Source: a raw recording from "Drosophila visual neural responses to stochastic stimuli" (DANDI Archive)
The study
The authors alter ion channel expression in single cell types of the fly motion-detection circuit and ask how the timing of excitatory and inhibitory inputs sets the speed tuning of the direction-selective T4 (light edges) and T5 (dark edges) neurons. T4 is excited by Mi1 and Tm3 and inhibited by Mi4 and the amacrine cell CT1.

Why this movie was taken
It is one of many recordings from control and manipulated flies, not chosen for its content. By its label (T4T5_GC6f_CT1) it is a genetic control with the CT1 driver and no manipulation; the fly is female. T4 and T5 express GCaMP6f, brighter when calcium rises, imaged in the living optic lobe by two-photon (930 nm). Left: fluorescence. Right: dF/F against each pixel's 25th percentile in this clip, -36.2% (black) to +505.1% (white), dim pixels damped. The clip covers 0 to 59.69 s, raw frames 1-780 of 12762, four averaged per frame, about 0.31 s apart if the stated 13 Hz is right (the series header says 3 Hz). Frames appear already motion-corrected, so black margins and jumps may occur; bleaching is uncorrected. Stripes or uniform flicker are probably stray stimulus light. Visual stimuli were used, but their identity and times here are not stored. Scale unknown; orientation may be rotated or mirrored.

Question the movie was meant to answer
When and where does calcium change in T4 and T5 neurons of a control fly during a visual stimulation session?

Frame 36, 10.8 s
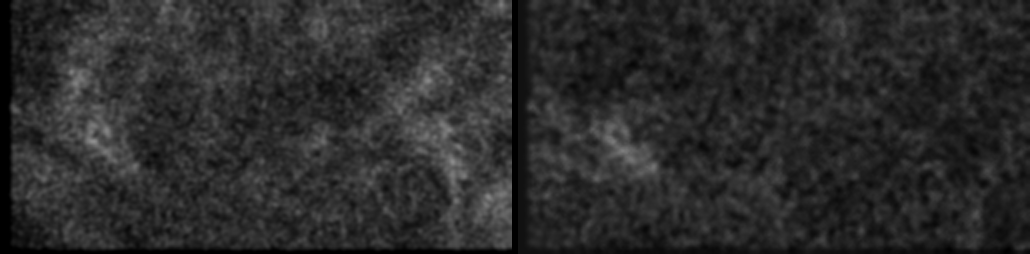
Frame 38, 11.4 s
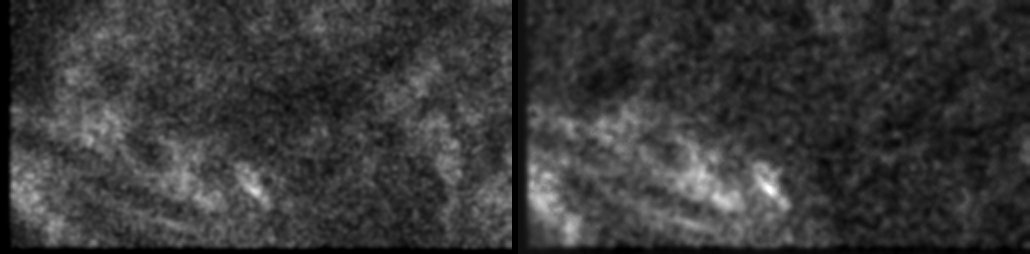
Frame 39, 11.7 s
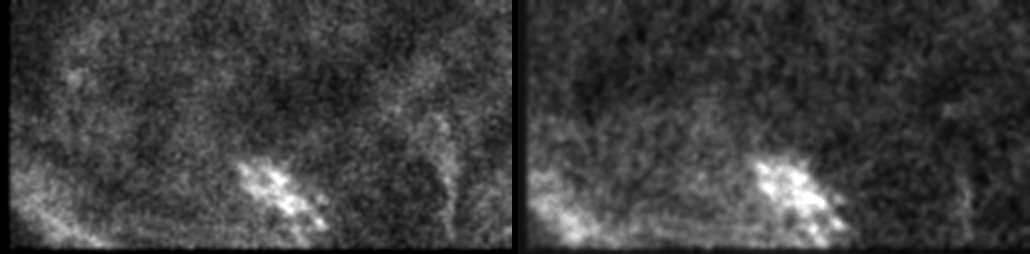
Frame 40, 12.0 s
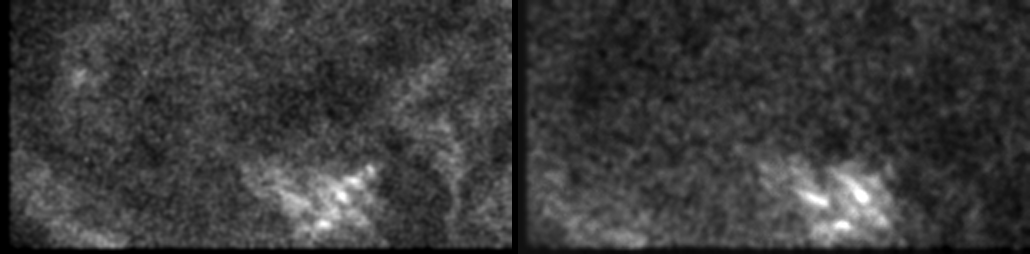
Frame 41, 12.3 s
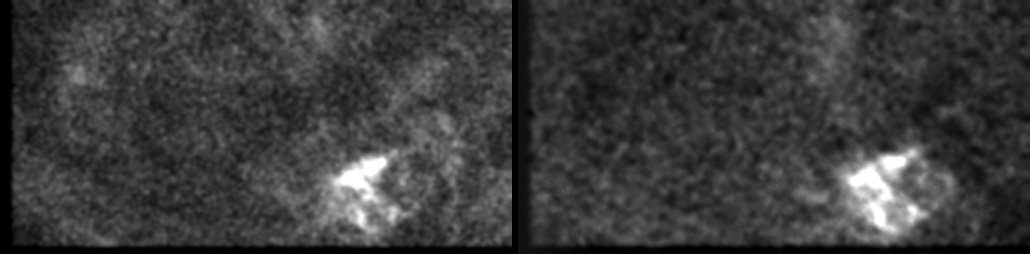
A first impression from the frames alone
Two adjacent fine processes appear to divide by screen polarity, one with brightening and one with darkening, whichever way the wave runs. Seen in frames: the outer tail sharpens in raw fluorescence, with weak dF/F, around 10.8-11.7 s and 33.8-35.7 s, and a weak tail is visible in raw fluorescence at 57.8-59.7 s. These are all phases when the stray light is rising or about to rise, although waves 1 and 3 run in opposite orders. The inner curved process instead shows calcium at 24.6-25.5 s and again at 46.2-46.5 s and 49.2 s, when the light is falling, although waves 2 and 4 also run in opposite orders. The earlier notes treat each appearance separately, mostly as possible focus change. Established: T4 prefers light edges and T5 dark edges, and single cells should also be direction selective. Inference: these could be T4-like and T5-like neurites, or bundles mixing several direction subtypes, which would give polarity selectivity without direction selectivity. The main alternative is a small focal shift that repeats with each brightening.

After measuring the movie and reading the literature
Neighbouring nerve fibres separately signal brightening and darkening
In one fly's motion-sensing brain region, a thin strand lit up in both recorded brightening sweeps and its neighbour in both darkening sweeps, whichever way the activity ran, as would be expected if they carry the known light-edge and dark-edge motion cells, though cell type was not tested.

What could not be tested comes first: there is no T4-only or T5-only label here, focus depth cannot be measured, the stimulus is not stored, and only two full cycles (780 of 12,762 raw frames) were supplied.

Within that limit the observation holds for one pair of strands in one fly. The outer tail rises in 2 of 2 complete brightening waves (z 5.1, 8.8) and 0 of 2 darkening waves (at most 1.2). The inner strand rises in 2 of 2 darkening waves (14.3, 12.0) and 0 of 2 brightening ones (at most 1.2); blank windows stay at or below 2.0. The second pair of waves sweeps the other way. A third, truncated brightening gives a weak tail at frames 191-192. After registration the inner ridge lies in the same place, within a few displayed pixels, in both darkening waves.

Processing is an unlikely source. Averaging four raw frames and smoothing by one pixel can blur neighbouring fibres and brief timing, but cannot assign opposite polarities to two strands; dF/F was not used. The excerpt is the real weakness, because two cycles can mislead. Spill is countered by the arm being brightest when the tail is quiet, and stray light by silent plateaus. Registration explains neither trace beyond the shuffled 95% level, but a z-shift remains possible.

The biology is mostly expected. T4 cells prefer light edges and T5 dark (PMC7069908). T4 fibres run in chiasm bundles and T5 fibres in interleaving sheets (PMC6797552). A strand mixing direction subtypes would keep polarity and lose direction. That identity and that mechanism are inferred.

Some results count against a general claim. In a scan that does recover both targets, windows pairing light and dark within one direction outnumber windows pairing both directions within one polarity (68 and 20, against 23 and 16), so much of this field is direction-like and these strands are exceptions. No strand pair was identified in 5 other movies. A fixed lower-left box is clearly ON-only in 3 of 6 movies, ambiguous in one and not shown in two with large motion jumps. Strands lit in both brightening waves appear in rec_15982465, but blank windows there hold events nearly as large or comparable.

The source paper could not be read. I hold the observation as real for this pair, the T4/T5-fibre reading at about 70%, and the result as a new case of a known kind. Averaging every edge in the full recording, with T4-only and T5-only flies, would settle it.

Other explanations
1. Repeating focal shift (10%). For: tissue moves 2-4 displayed px in some waves, and z is not measurable. Against: shift has the same sign in W1 (ON) and W2 (OFF); registration explains no more of either trace than the 95% circular-shift null, with one exception short of it: R2 0.157 against null median 0.079, 95% 0.232 for the outer tail.
2. Stray light or spill from the arm (3%). Against: silent bright plateaus; arm very bright at frames 42-43 and 82 (848, 1069, 957 raw units) while the tail reads 54, 38, 25.
3. Two unresolved single-direction fibres within one strand. This is a version of the main explanation; registered ridges coincide within a few px, but optical resolution cannot exclude it.
4. Off-target or wide-field cell with ON or OFF responses (9%). Would also fit the long outer response; untested.
5. Chance selection (8%). A scan of 2,079 placements, which does find both targets, gave 11 ON-only-both and 14 OFF-only-both windows, many of them on these two strands. From the marginals I calculate, by hand, 23 joint W1-W3 hits against 14.7 expected, 16 W2-W4 against 4.5, but 68 W1-W2 against 12.5 and 20 W3-W4 against 5.3. Windows overlap, so these are not independent tests.

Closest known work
Nearest: PMC7069908 (opened, passages). Review: T4 responds to moving ON edges with little OFF response, T5 the reverse (Maisak et al. 2013). Same polarity split; the passages do not show neighbouring fibres in a fly labelling both.
PMC6797552 (opened, passages). Electron microscopy of the second optic chiasm: T4 fibres in bundles, T5 in interleaving sheets. Same predicted geometry, no activity.
PMC5582866 (opened, passages). ON in T4 and OFF in T5 for all four subtypes; no fibre recordings in the passages read.
PMC5047565 (opened, keyword passages). T4/T5 terminals and diagonal motion; nothing on fibres in the passages read.
PMC6338461 (not opened, seen in search). T4/T5 connectome comparison.
Left as new: only the sight of one adjacent ON/OFF strand pair in one fly.

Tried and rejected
My first scan missed the known targets, so its low counts were discarded; the finer scan recovers both and replaces it. My first impression that the inner ridge differs between waves was withdrawn after registration. Lower-left band as a repeat in every movie: rejected, clear in 3 of 6. The hand-drawn masks of a check were chosen after seeing the maps; the fixed box of a check gives the same answer in those three. Strands in rec_15982465: ON peaks at matching offsets (13.3/20.1; 10.2/5.2), but blank windows reach 10.7 and 4.9, and a W2 diagonal event of 5.6 does not exceed them, so supportive only and no OFF strand is claimed. OFF-only scan windows elsewhere: 0, 12 and 9 of 2,079; ON-only 20, 18 and 16; not inspected as structures. Focus regression, arm spill and stray-light scaling found no support.

